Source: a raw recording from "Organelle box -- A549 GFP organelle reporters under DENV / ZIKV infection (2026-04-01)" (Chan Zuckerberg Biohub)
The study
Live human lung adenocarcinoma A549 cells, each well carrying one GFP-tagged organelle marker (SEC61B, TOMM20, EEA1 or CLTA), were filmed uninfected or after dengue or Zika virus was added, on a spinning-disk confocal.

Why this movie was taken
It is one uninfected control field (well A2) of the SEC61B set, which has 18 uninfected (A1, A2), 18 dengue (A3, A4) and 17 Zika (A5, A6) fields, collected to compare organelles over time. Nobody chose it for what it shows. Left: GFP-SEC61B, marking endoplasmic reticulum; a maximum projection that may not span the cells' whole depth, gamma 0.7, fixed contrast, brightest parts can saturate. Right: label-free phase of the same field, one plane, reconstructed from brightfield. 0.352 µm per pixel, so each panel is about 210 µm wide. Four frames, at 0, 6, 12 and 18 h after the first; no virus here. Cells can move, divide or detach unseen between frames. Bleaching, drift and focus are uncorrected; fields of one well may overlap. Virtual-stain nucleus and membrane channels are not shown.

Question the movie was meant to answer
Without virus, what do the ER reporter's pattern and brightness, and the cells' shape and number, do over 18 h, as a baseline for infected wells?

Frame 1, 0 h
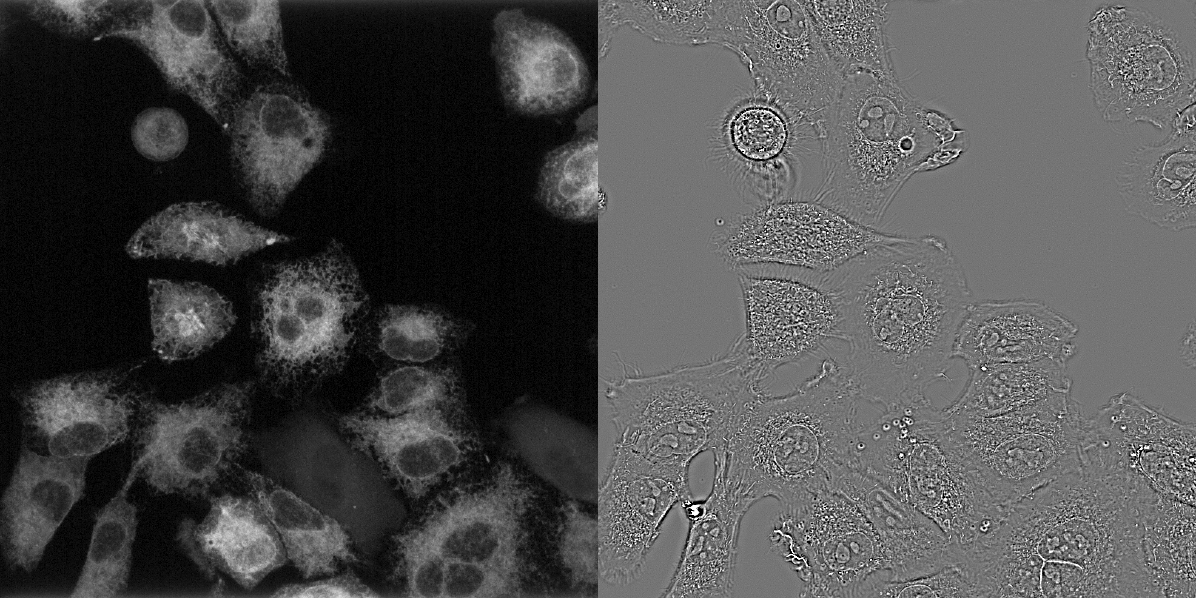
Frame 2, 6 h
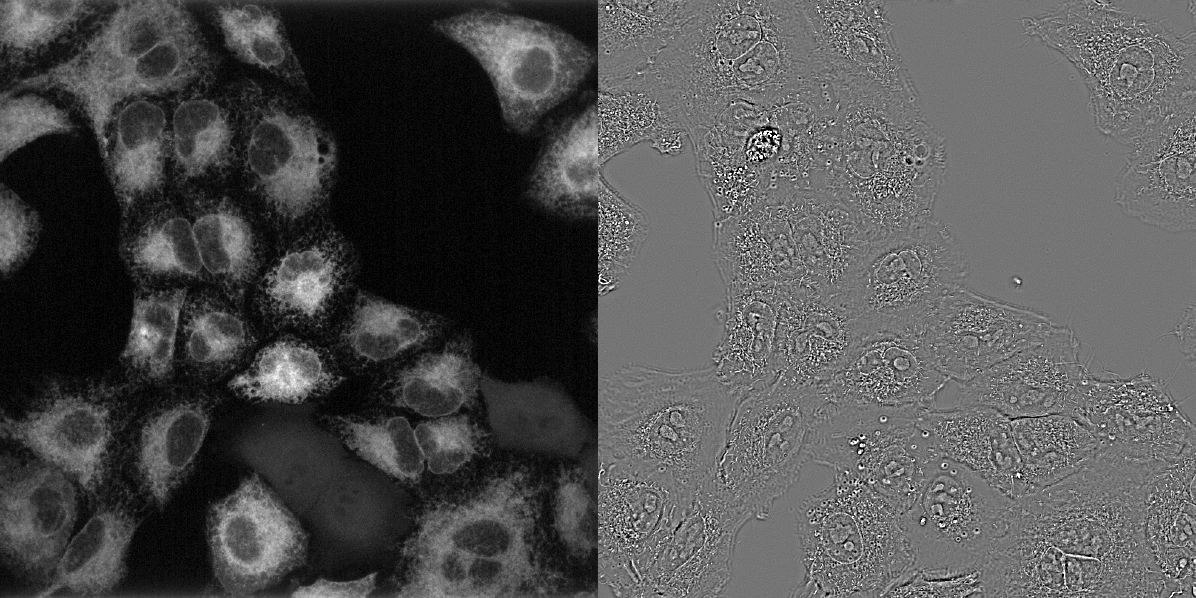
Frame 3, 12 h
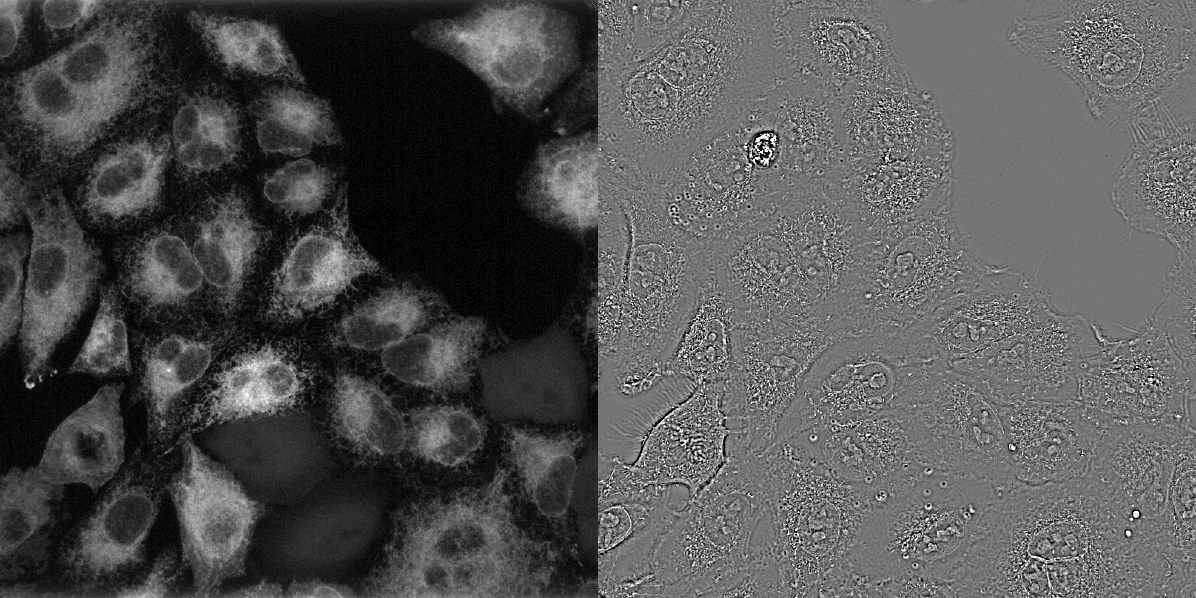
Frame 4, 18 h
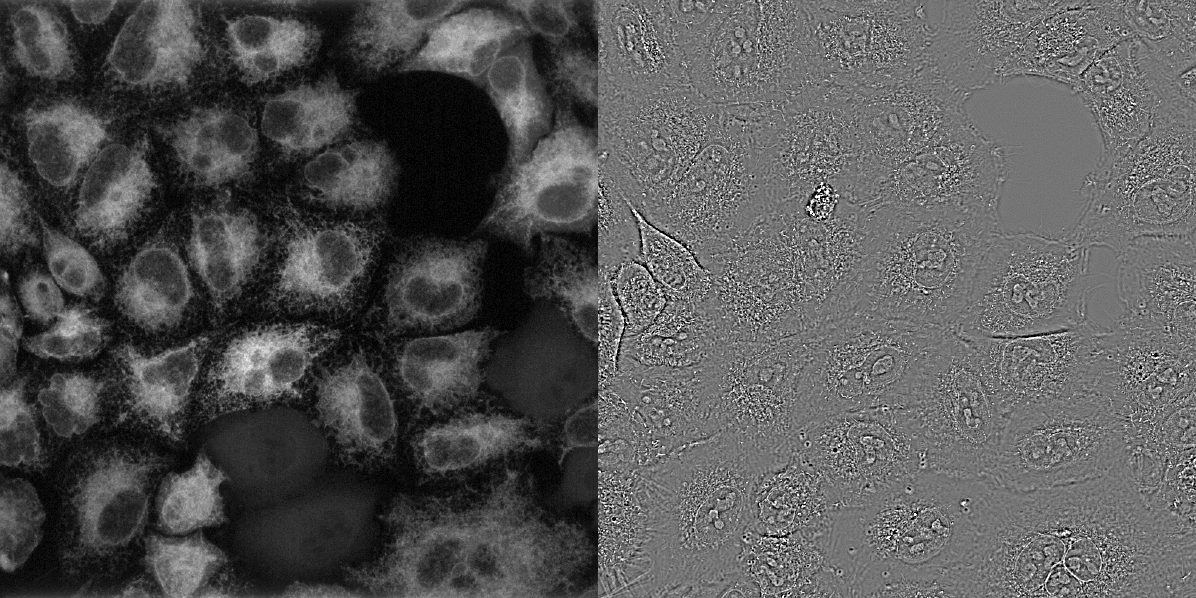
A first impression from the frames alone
Two adjacent cells share a bright central ER tangle without a nuclear void, and both give way to pairs. Both cells carry a coarse, bright ER tangle where a nuclear void would be expected, and phase shows no nuclear outline or nucleoli in either. Retraction fibres join them, and by 6 h a pair of smaller cells stands in each place. The shared rare state suggests sisters with correlated cell-cycle timing, caught in an ER reorganisation before or around division. Established metaphase ER leaves the spindle region empty, as in the 12 h contracted cell, so the tangle would be a different stage, perhaps prophase envelope folding or ER invading a collapsing nucleus. A contracted cell with ER stacked above a hidden nucleus remains possible. No division was seen.

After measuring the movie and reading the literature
Two neighbouring cells probably caught entering division
Two neighbouring lung-cancer cells (2 of 2) showed no visible nucleus and a bright knot of endoplasmic reticulum at their centre, and six hours later a pair of cells stood in each place, which fits early cell division, although no division was filmed.

The tests that would settle this could not be run: there is no chromosome or lamin channel, no z-stack, no frame before 0 h and none between 0 and 6 h. The stage, the division and the kinship are therefore inferred.

What is seen: at 0 h two neighbours (2 of 2) have a coarse bright ER knot at the centre, retracted edges with fibres, and phase granules right across with no nuclear outline or nucleoli. The deepest enclosed GFP dip is 0.07 and 0.05, against 0.11-0.41 in five isolated interphase cells and 0.77 in a cell with an obvious void, so the measure finds a void when there is one. Phase-core texture is 0.79 and 0.88 against 0.38-0.76.

Several measurements do not help or go the other way. Mean core brightness (1.51, 1.81) lies within interphase (0.92-1.90), a simpler phase ratio overlaps interphase, and mitosis-like cells do not share the high phase-core value (0.62-0.66).

At 6 h a pair stands in each place. The upper is a mirror image and still visible at 18 h; the lower is irregular. Summed GFP is 1.34 and 1.44 times the earlier cell's, more than the 1.13-fold brightening of a control region. Growth, border error or incoming cells could make up the excess, so mass balance does not prove division.

Early mitosis in flat cells is the best reading (about 72%): outline lost, edges retracted, pairs afterwards. The 12 h cell with a starfish-shaped void would be a later stage. The main rival is a contracted interphase cell with a hidden nucleus. The maximum projection could produce this: ER above or below a nucleus is added into the void, it may not span the cell, and phase is one plane. Clipping is excluded at 0 h.

Partial look-alikes occur in 2 of 5 other movies, one cell each; none equally bright, 0 adjacent pairs. The fibres show withdrawal from shared ground, not kinship. Sister cells do share cycle timing elsewhere (ρ = 0.73), so two neighbours in one stage would be ordinary, but this is one pair.

No paper accompanies the record and none was found. The nearest opened work describes pericentrosomal gathering of RTN4 from prophase; another shows the cleared zone with this marker. Only the SEC61B knot in flat A549 cells was not found, in a limited search. It is most likely an ordinary snapshot of division, and a practical caution: a central ER clump without a visible nucleus need not be viral.

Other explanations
1. Contracted interphase cells, ER stacked over a nucleus lying outside the single phase plane. For: contraction gives shallow voids (interphase triangle cell 0.11) and ordinary mean core brightness (1.51, 1.81 against 0.92-1.90). Against: the contracted interphase cells seen keep a nuclear outline in phase; pairs follow in both places. About 18%.
2. Prophase with an intact folded envelope: a sub-case of early mitosis, about 30% of it. For: inward fluctuations of the nucleus before envelope breakdown (abstract). Against: the prophase-like cell in uninfected2_7 keeps a mottled void (0.49).
3. Late mitosis or mitotic exit. Against: one central knot, no paired voids, no furrow. About 4%.
4. Something else, including an injured or unusually contracted cell. About 6%.
Separate question, lineage: other cells moved into one or both places by 6 h. Cannot be excluded at 6 h spacing and would explain the GFP excess. About 15-20%.
Display or saturation artefact: no clipping at 0 h, neighbours sharp; under 3%. Projection is treated under rival 1 and in the full report.

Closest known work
Nearest opened: PMC13337110 (passages): tubular-ER protein RTN4 gathers around centrosomes from prophase and peaks in prometaphase in HeLa; similar distribution in several cell types. Same: ER material gathers near the cell centre in early mitosis. Differs: RTN4, not SEC61B; Calnexin was not clearly enriched there in prometaphase; no neighbour timing.
PMC9066052 (passages): GFP-Sec61β in mitotic RPE-1 cells, with a membrane-free spindle zone. Same marker, different (cleared) appearance.
PMC3501164 (passages): review; envelope membrane is absorbed into the ER in mitosis, and mitotic ER shape varies between cell types.
PMC5778756 (passages): mitotic entry in HeLa cells kept flat by Rap1*; microtubules, not ER.
PMC6299096 (passages): sister intermitotic times correlate, ρ = 0.73 in 80 pairs, colon cancer line; not A549, no ER.
Not opened, abstracts only: PMC10338514 (nuclear fluctuations before envelope breakdown); PMC9106588 (adhesion loss and retraction fibres at mitotic entry).
Left as new: only the appearance of a coarse SEC61B knot in two flat neighbouring A549 cells.

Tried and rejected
- Centre/annulus GFP as sole detector: some clicks missed the nucleus, interphase up to 1.62.
- Centre/annulus phase ratio, GFP CV, GFP core minimum and mean core brightness: none separates the two cells from interphase.
- Phase-core texture as a general mark of mitosis: rejected, mitosis-like comparators 0.62-0.66.
- Mass balance of the round 0 h cell against the pair above it: its projected signal (about 405) is too low to use.
- Fate of the two look-alikes at 18 h: small close cells nearby, identity not secure.
- Whether the central multinucleate cell also divided: suggestive only.
- Not run: enclosed-dip measurement on every cell of all six movies, and on the uninfected1_2 look-alike.

